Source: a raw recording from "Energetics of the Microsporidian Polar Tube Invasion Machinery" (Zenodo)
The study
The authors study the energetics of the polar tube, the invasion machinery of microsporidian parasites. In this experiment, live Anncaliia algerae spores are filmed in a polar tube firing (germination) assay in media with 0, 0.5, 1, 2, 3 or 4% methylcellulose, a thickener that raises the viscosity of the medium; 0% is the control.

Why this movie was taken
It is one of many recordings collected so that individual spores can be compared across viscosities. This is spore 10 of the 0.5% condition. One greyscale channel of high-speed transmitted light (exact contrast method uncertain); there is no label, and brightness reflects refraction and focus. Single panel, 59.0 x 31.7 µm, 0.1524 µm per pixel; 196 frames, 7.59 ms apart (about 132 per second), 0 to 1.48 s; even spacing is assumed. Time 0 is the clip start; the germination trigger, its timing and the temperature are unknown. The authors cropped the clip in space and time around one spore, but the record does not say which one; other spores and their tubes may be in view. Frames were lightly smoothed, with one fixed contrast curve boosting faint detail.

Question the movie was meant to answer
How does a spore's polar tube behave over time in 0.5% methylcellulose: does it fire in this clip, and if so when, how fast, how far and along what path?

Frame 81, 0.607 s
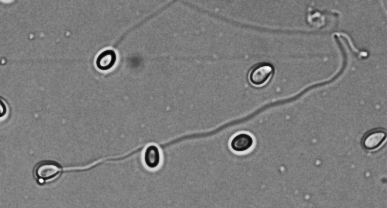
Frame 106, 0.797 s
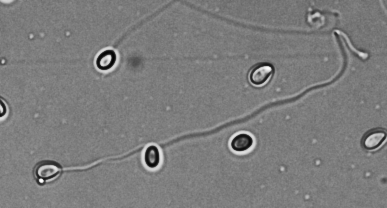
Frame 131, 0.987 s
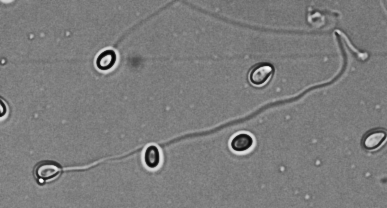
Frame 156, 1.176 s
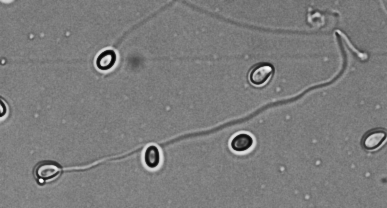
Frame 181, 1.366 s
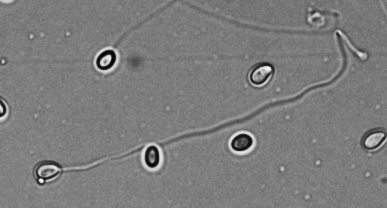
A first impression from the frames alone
A small refractile club appears at the tip but never swells into a round sporoplasm. Seen: after extension has almost stopped, a compact body roughly 1-1.5 µm across appears at the tube end. It is a club in every frame from about 0.706 s and stays attached without clear growth for about 770 ms, to the clip end. Established: the tube normally delivers the whole sporoplasm, and the notes record a control spore whose round body swells within about 50 ms. Inference: the tip opened and only a little cargo left, or the front of the sporoplasm is held at the exit. This may be an arrested delivery state. An unopened swollen tip or a plug of everted tube material would look similar.

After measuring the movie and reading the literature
A parasite's injection stalls after a small drop
In one of six filmed spores, the microsporidian's polar tube opened with a jerk and let out only a small drop that stopped growing within about 0.1 s and stayed that way to the end of the clip, whereas four of the other five swelled into larger round bodies; the drop's apparent early flicker comes from frames stored out of order.

What could not be tested comes first: there is no label, one spore, and filming stops about 1.4 s after firing began, while complete germination takes about 1.6 s. What the club contains, and why it stops, are therefore inference.

A microsporidian fires a thin tube and pushes its cell, the sporoplasm, out of the far end. Here the tube fires, hooks, and ends in a small bright club that does not become a large round body.

The first reader's timing fails. Six file frames (80, 81, 87, 91, 92, 93) are out of order: the hook jumps back and forth, and re-sorting gives one smooth event that pixels elsewhere in the field independently support. The club emerges once, at about 0.676 s. The flicker is an artefact of stored order; the club, steady over frames 94-196, is not.

The main claim holds in this 1 spore. The core reaches 1.05 µm within about 0.1 s and stays at 1.06-1.11 µm, with no rise in summed signal. The same measure detects growth elsewhere: 4 of the 5 other movies end with a larger body, 3 of 3 in the same 0.5% medium. None of the 5 keeps a small club. The fifth, a 0% spore, shows a tip dot that becomes more tube, so tip dots are not automatically cargo. Against a sharp contrast: for the first five frames our club is about as wide as the core in 0% spore 14 (1.00 against 1.05 µm), though with less signal.

A real release is likely. Emergence comes with a tube shift of up to 2 px, against at most 0.5 px shortly before, and a change inside the spore. Whether the tube drained is less clear. Its contrast falls 0-19%, against 41-55% in 0.5% spore 8 with focus steady in both; but 0% spore 14 overlaps, and 0% spore 2 loses about 20% with no release. This supports a part-filled tube without proving it.

I put partial release that stalled at 55%, delayed delivery 22%, a small or collapsed sporoplasm 12%, a plug 9%, and an end-on tube 2%. The nearest known result, PMC7526891, describes occasional incomplete germination with no cargo at a usually straight tip; the source paper reports some germinated spores that keep their nuclei. What is left as new is one hooked tube that released a small fixed drop: a variant of a known failure. The source passages read use these movies for tube kinematics and do not report it.

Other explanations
(1) Delayed ordinary delivery after the clip: 22%. For: clip ends before the usual 1.6 s total; nuclei are known to pause in the tube. Against: in 4/4 comparison movies the body keeps growing straight after emergence.
(2) Complete but small or collapsed sporoplasm: 12%. For: spore interior change, tube jerk, 10-19% dimming of the proximal half; early core size like 0% spore 14. Against: no larger body before the club at 7.6 ms sampling; smaller dimming than 0.5% spore 8.
(3) Swollen closed tip or plug of everted material: 9%. For: no label; tip widens slowly from 0.62 s. Against: a plug does not predict the jerk or the spore change.
(4) End-on or refocused tube end: 2%. A real trap: 0% spore 2 has a ring-like tip dot for about 0.4 s that becomes more tube. Against here: emergence in 2-4 frames, solid blob on an in-focus in-plane tube, no later extension; at the 0% spore 2 dot the tube shifts at most 0.8 px.
(5) Stored-order artefact: accounts for the 0.60-0.70 s flicker, cannot make the club, which is steady over frames 94-196.

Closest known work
PMC7526891 (opened, passages): nearest. A. algerae germination has elongation, static and cargo phases, about 1.6 s in all; waves flatten as cargo emerges; complete tubes are hooked. Incomplete germination is seen 'occasionally': tube not fully extended, or extended with no cargo at the tip, ends straight. Same: a stall after firing. Left as new: a hooked tube that lets out a small fixed drop, in 1 spore.
PMC10942582 (opened, passages): source; nuclei pause mid-tube, 4/25 germinated spores keep nuclei. Same: delivery can fail after firing. Differs: no tip club found in passages read.
PMC10931468 (opened, passages): Vairimorpha necatrix, 9% of events eject no sporoplasm. Differs: no partial body described.
PMC10865828 (opened, passages): Nosema bombycis sporoplasm is a droplet attached at the tip for minutes, irregular then round. Same: attached irregular nascent body, which also favours rivals 1 and 2; differs: species and time scale.
PMC10381864 (opened, keyword passages): no relevant passage found.
PMC7021473 (abstract only, not opened): isolated N. bombycis sporoplasm 3.64 µm.

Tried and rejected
File order at face value (burst, retraction, second burst): rejected by two separate image regions. Misorder scan of six movies: strong flags only for the six main-movie frames; weak flags (1-5%) during extension in the main movie, 0% spore 2 and 0% spore 14 not interpreted. Halo-included area: unstable, not used for growth. Fixed-line tube contrast (main -10% then -6%; 0% spore 14 -12 to -26%; 0.5% spore 2 about -45%; 0.5% spore 8 about -50%): tube movement and the -20% drift in 0% spore 2 without release confound it, so it was repeated with local tracking and still-spore focus checks; even so only 0.5% spore 8 separates cleanly. 0.5% spore 2 drifts and refocuses and is not used as a contrast control. Proximal contrast noisy. Mean intensity shows no lamp jump. Literature searches found no direct match. Methylcellulose as cause: not testable from one spore; 3/3 other 0.5% spores opened formed a round body.

